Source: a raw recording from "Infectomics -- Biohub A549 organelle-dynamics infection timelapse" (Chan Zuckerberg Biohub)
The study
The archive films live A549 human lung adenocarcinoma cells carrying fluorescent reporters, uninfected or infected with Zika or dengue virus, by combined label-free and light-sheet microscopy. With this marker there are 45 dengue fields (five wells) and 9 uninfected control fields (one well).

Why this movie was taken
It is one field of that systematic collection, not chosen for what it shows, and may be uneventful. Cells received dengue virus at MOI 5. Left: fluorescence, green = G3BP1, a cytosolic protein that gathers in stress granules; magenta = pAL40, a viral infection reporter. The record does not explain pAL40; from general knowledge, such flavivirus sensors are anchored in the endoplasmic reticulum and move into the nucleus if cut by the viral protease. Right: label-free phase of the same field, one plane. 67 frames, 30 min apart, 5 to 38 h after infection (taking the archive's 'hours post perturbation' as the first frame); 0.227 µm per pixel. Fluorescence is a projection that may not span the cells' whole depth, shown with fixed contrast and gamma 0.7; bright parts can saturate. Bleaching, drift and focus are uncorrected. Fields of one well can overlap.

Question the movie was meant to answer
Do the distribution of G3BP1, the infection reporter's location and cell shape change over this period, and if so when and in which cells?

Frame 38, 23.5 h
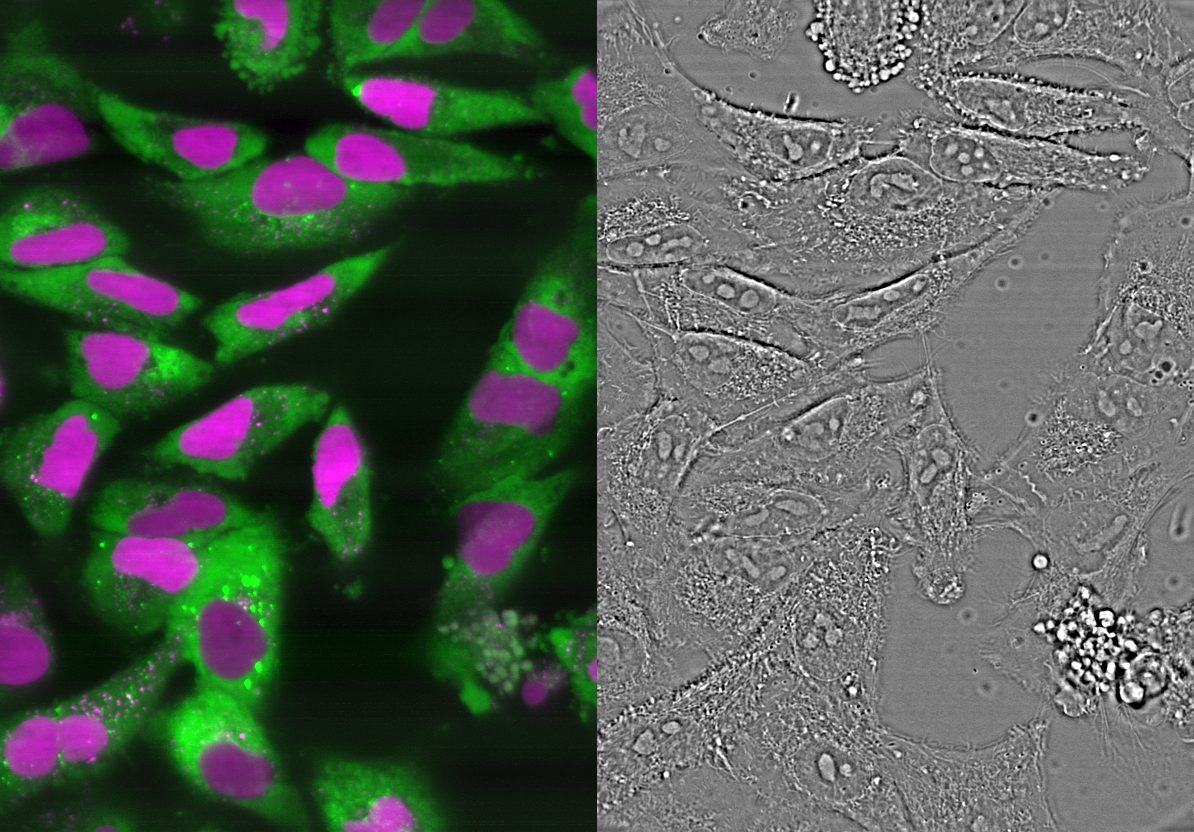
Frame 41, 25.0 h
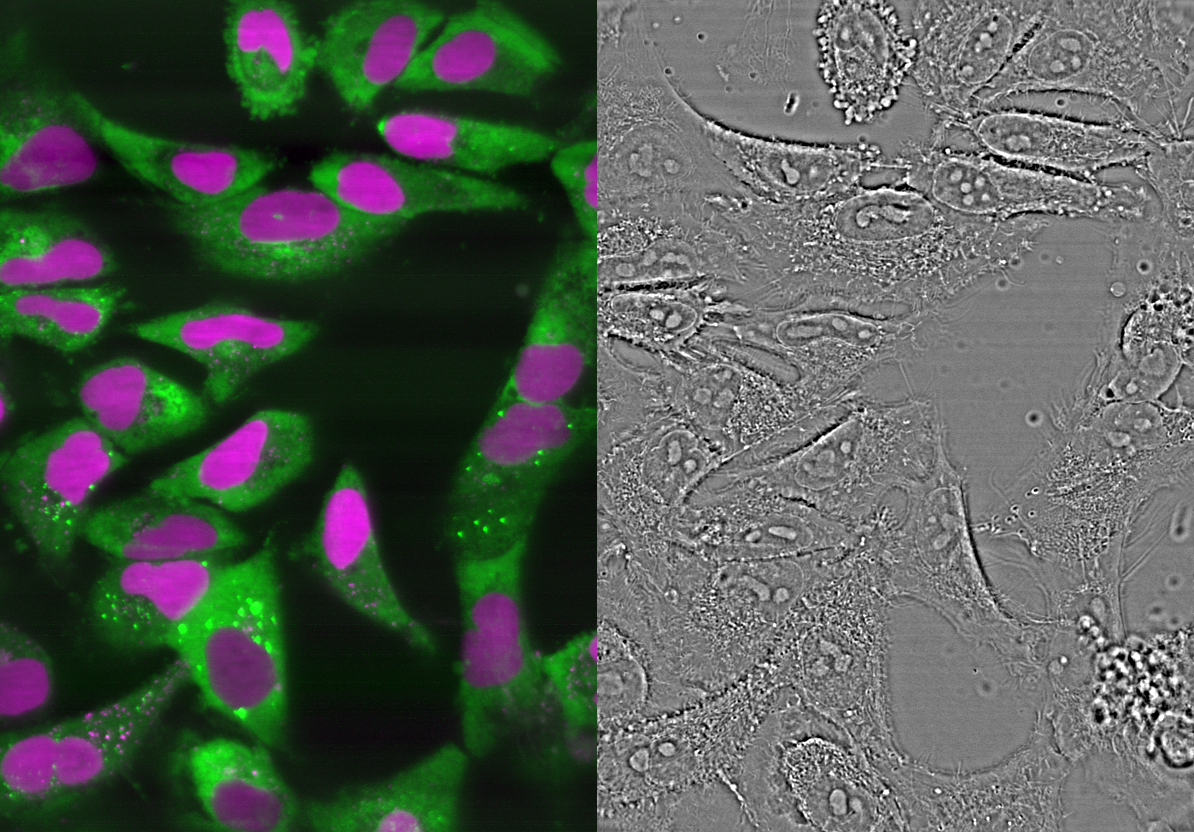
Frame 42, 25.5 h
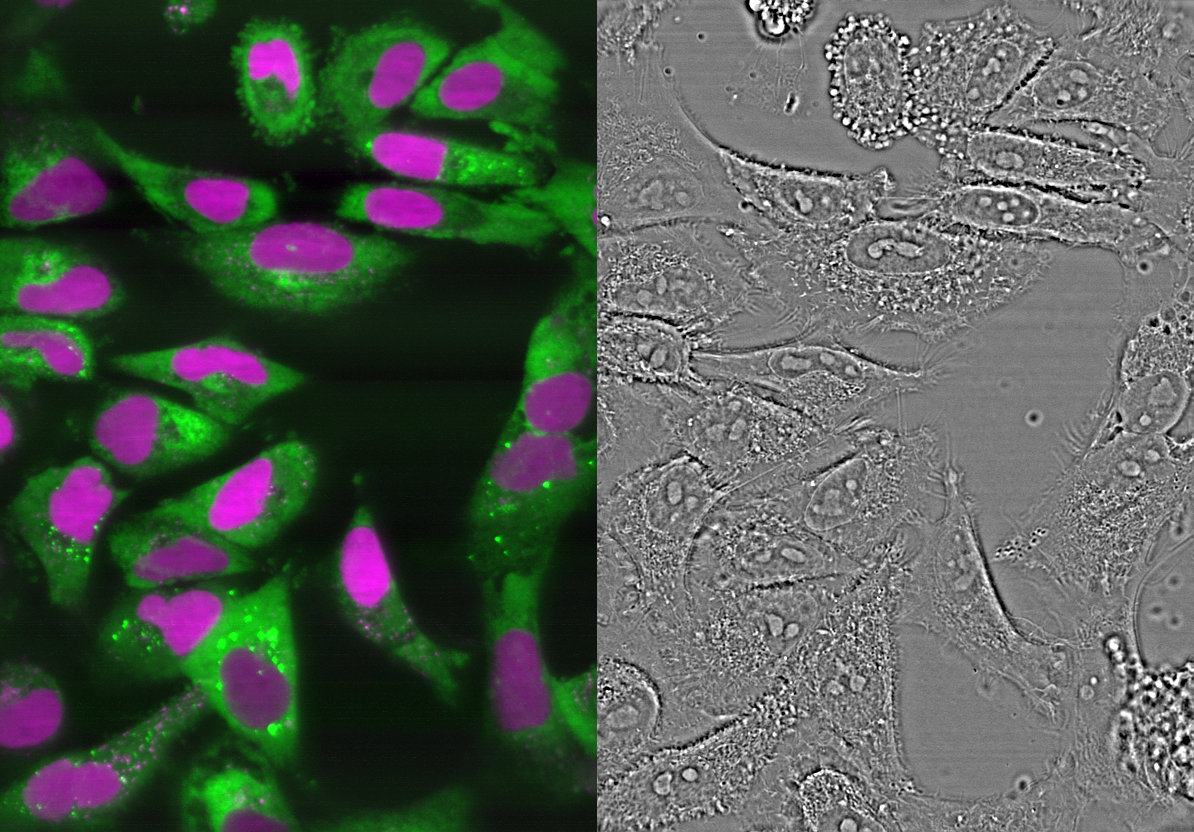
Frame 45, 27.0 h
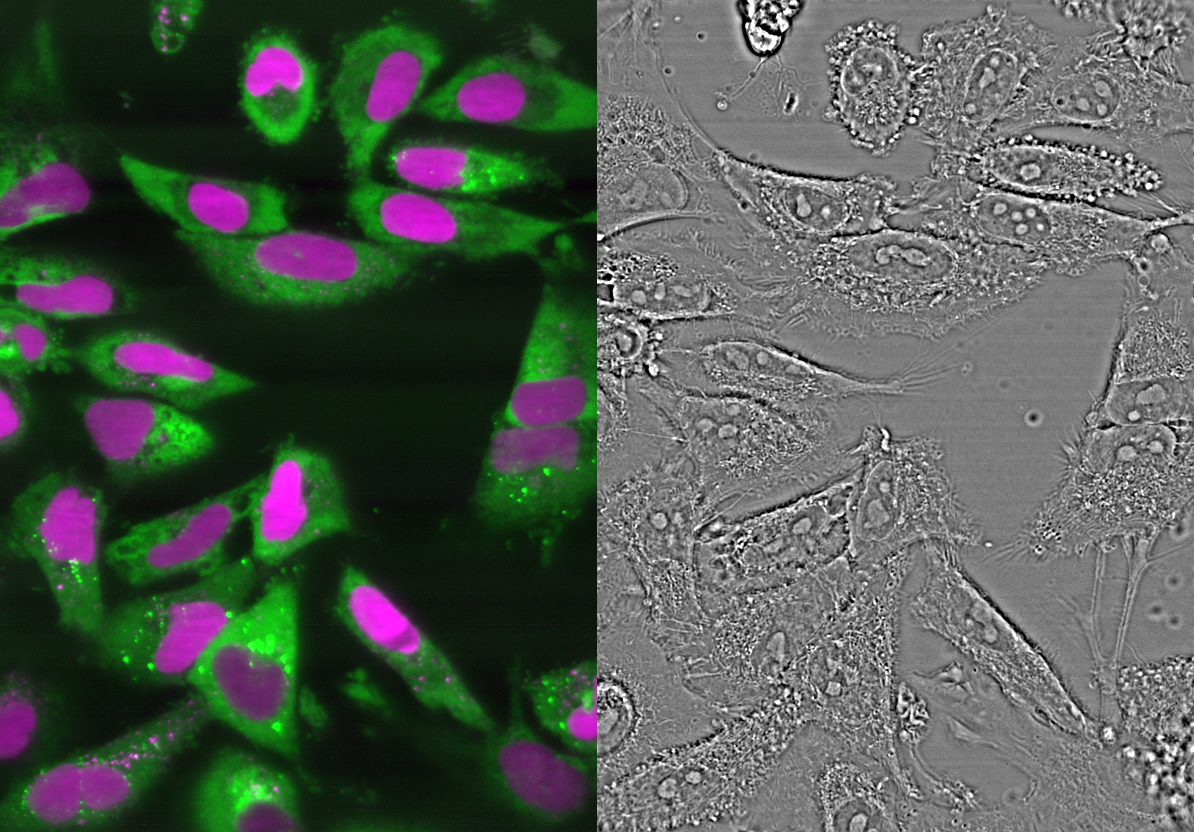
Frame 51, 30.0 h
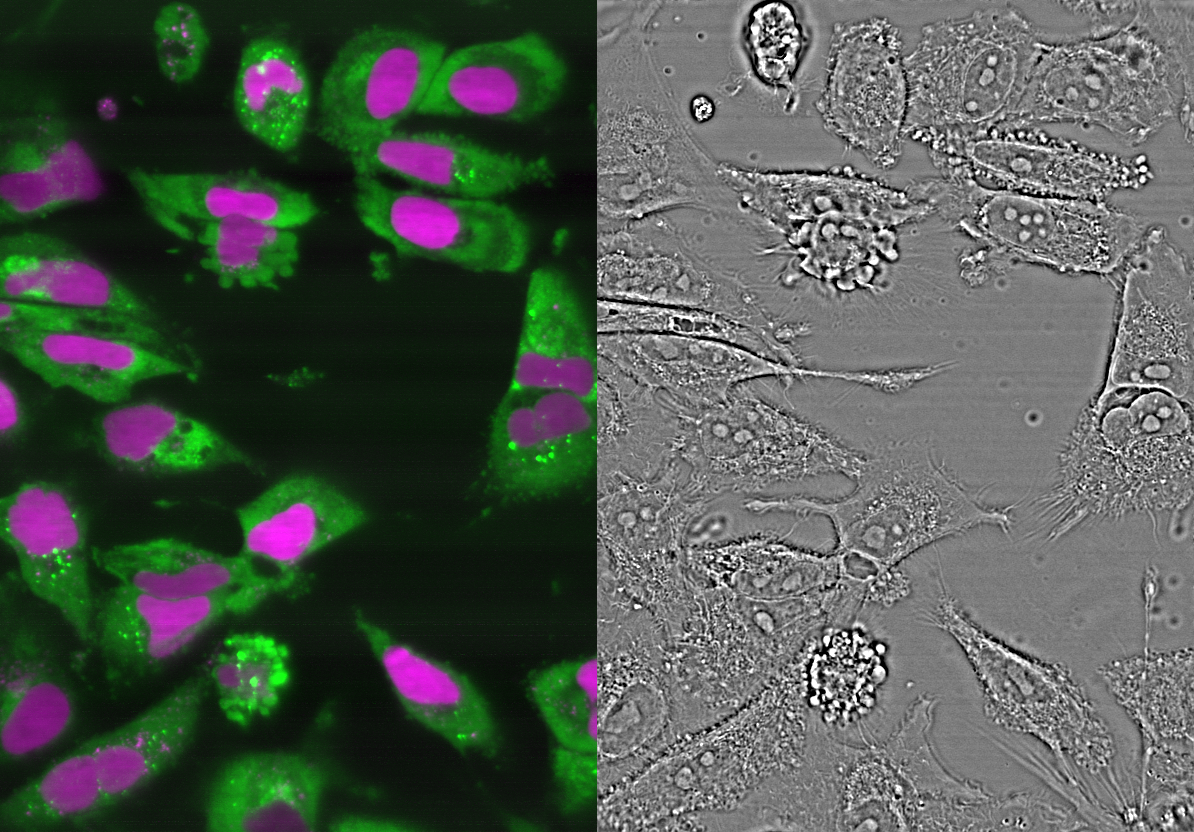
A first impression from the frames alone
Sister cells appear to develop the same perinuclear G3BP1 meshwork and vacuoles. Tracking back through the contact sheets, the vacuolated meshwork cell appears to be one daughter of the 20 h mitosis. The cell that appears to be its sister also gathers perinuclear G3BP1 from about 23.5 h and shows round G3BP1-excluding holes by about 26.5 h, while most other neighbours do not. If the tracking is right, the state may be inherited, for example as viral load or pre-existing membrane stress, rather than arising at random in each cell. Lineage is inferred from selected frames, and this is only one pair.

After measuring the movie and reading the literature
One sister pair looks alike; nine pairs do not
Two daughters of one dengue-infected cell both gathered the stress-granule protein G3BP1 beside the nucleus, with round holes in it, within about an hour of each other, but across nine tracked sister pairs (this one included) sisters were no more alike than randomly paired cells, so inheritance is not shown.

The test that inheritance needs came out against it. Nine sister pairs from four dengue wells could be tracked. Between 23.5 and 27.5 h sisters differed in perinuclear G3BP1 focus as much as shuffled cells (0.46 versus 0.38 log units, p = 0.78), and likewise in mesh texture (p = 0.38). Holes gave a hint of likeness (ICC 0.39, p = 0.15) that came from the flagged pair alone (ICC -0.06 without it). By eye 2 of 9 pairs share a clear perinuclear focus, 2 of 9 have it in one sister only, and 5 of 9 are weak, absent or unclear.

The flagged pair itself is real. A broad cell rounds at 20 h, splits by 20.5 h, and both daughters can be followed frame by frame. By eye, G3BP1 gathers on one side of the nucleus in both by 23.5 h, and round G3BP1-free holes appear in both at 25.5-26 h. Between 22.5 and 25.5 h the index rises from 2.5 to 5.4 in the lower cell and from 2.4 to 3.4 in the upper, about an hour behind. The upper cell's rise is ordinary for the field (percentile 46-71); only holes are high in both (percentile 78-96 at 25.5-27.5 h). The stage shift at 25-25.5 h follows the onset but coincides with the first clear holes. Those early holes lack a clear counterpart in the one phase plane.

The likeness does not last. The lower cell keeps its mesh and fills with phase-visible vacuoles at 33.5-36 h; the upper one's mesh fades near 27 h and returns as bright clumps near 29.5 h, with few vacuoles. Nor is the state special to this pair: an unrelated cell between them has perinuclear puncta and vacuoles, and foci, meshes or vacuoles occur in 4 of 4 dengue movies and not in 2 of 2 control movies by eye.

The most economical reading, an inference, is a common late infected state that two cells of the same age and history reached close together. Shared position is not excluded, since neighbours were not matched for distance. Against this reading stand the pair's close timing, its shared holes and pair P4. Nine noisy pairs cannot exclude a weak or brief effect, and eye scoring was not blind. Cause and mechanism are untested. Projection and fixed contrast could blur or hide texture.

Perinuclear ER gain in live dengue-infected cells (PMC9640912) and flavivirus relocation of stress-granule proteins (PMC6613768) are known. What remains is one suggestive pair without statistical support.

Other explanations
1) Inherited viral load or membrane stress makes sisters alike (about 12%). For: M5 timing and holes; P4. Against: no excess likeness in 9 pairs; R4 and Q8 discordant; M5 sisters diverge after about 26 h. 
2) Shared neighbourhood rather than lineage (about 10%). For: the sisters stay close and an unrelated cell between them also has puncta and vacuoles. No distance-matched test was run. 
3) Focus, shift or projection artefact (about 3%). The shift at frames 41-42 follows the onset at frame 38 but coincides with the first clear holes, so it may have changed their visibility; the holes persist in M5a long after. 
4) Mistracked sisters (under 1%). Against: the division and both daughters are seen in fluorescence and phase in consecutive frames.

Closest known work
Nearest opened: PMC9640912 (keyword passages): protease-released nuclear reporter plus ER marker in live dengue-infected U2OS cells; perinuclear ER signal rises with infection (14 infected cells), not in mock. Same: dengue, live single cells, perinuclear change. Differs: ER marker not G3BP1; no sister comparison in the passages read. 
PMC6613768 (opened, passages): Zika changes the distribution of stress-granule proteins and several SG markers colocalise with replication sites. Differs: Zika, immunofluorescence, no lineage in the passages read. 
PMC4081823 (abstract only): dengue non-coding RNA targets G3BP1/G3BP2/CAPRIN1. PMC9555206 (abstract only): Zika-induced vacuoles as a paraptosis sign in neural progenitors. PMC6848270 (abstract only): TRAIL response is nonheritable. PMC7932692 (abstract only): decay of sister similarity in bacteria. 
Left as new: only a single-pair description of similar timing of a G3BP1 pattern in dengue-infected sisters, without statistical support. My 10 searches found no paper on this comparison.

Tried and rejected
Automatic mitosis detection by grey colour missed several, including the frame 31 one, so divisions were found by eye in frames 12-47 (16-51 in the main movie). R1 (tracks merged; one sister died), Q1 and Q4 (crowded nuclei) were left out of the statistics after viewing their crops, as were divisions with a daughter leaving the field. M3b jumps cells after about frame 50 and M5b after about 60, hence the window of frames 38-46. Q8 was born at frame 36-37, so is younger. Control nuclei could not be segmented because the reporter stays out of them; a whole-field local-focus fraction at frames 36-66 is 1.8-3.8% in the 4 dengue movies and 0.7-2.0% in the 2 controls, overlapping slightly (other3 1.8% at frame 60 vs other8 2.0% at frame 40), and at frame 10 one control (2.9%) is within the dengue range (2.8-3.2%), so this is weak evidence. Eye scoring was not blind. Not run: distance- and birth-time-matched neighbours, within-movie shuffles, independent wells beyond these four, any marker stain. The display (8-bit, gamma 0.7, fixed contrast, possible saturation) and a projection that may miss depth could blur, merge or hide mesh and holes; the index was computed after undoing gamma but cannot undo saturation.

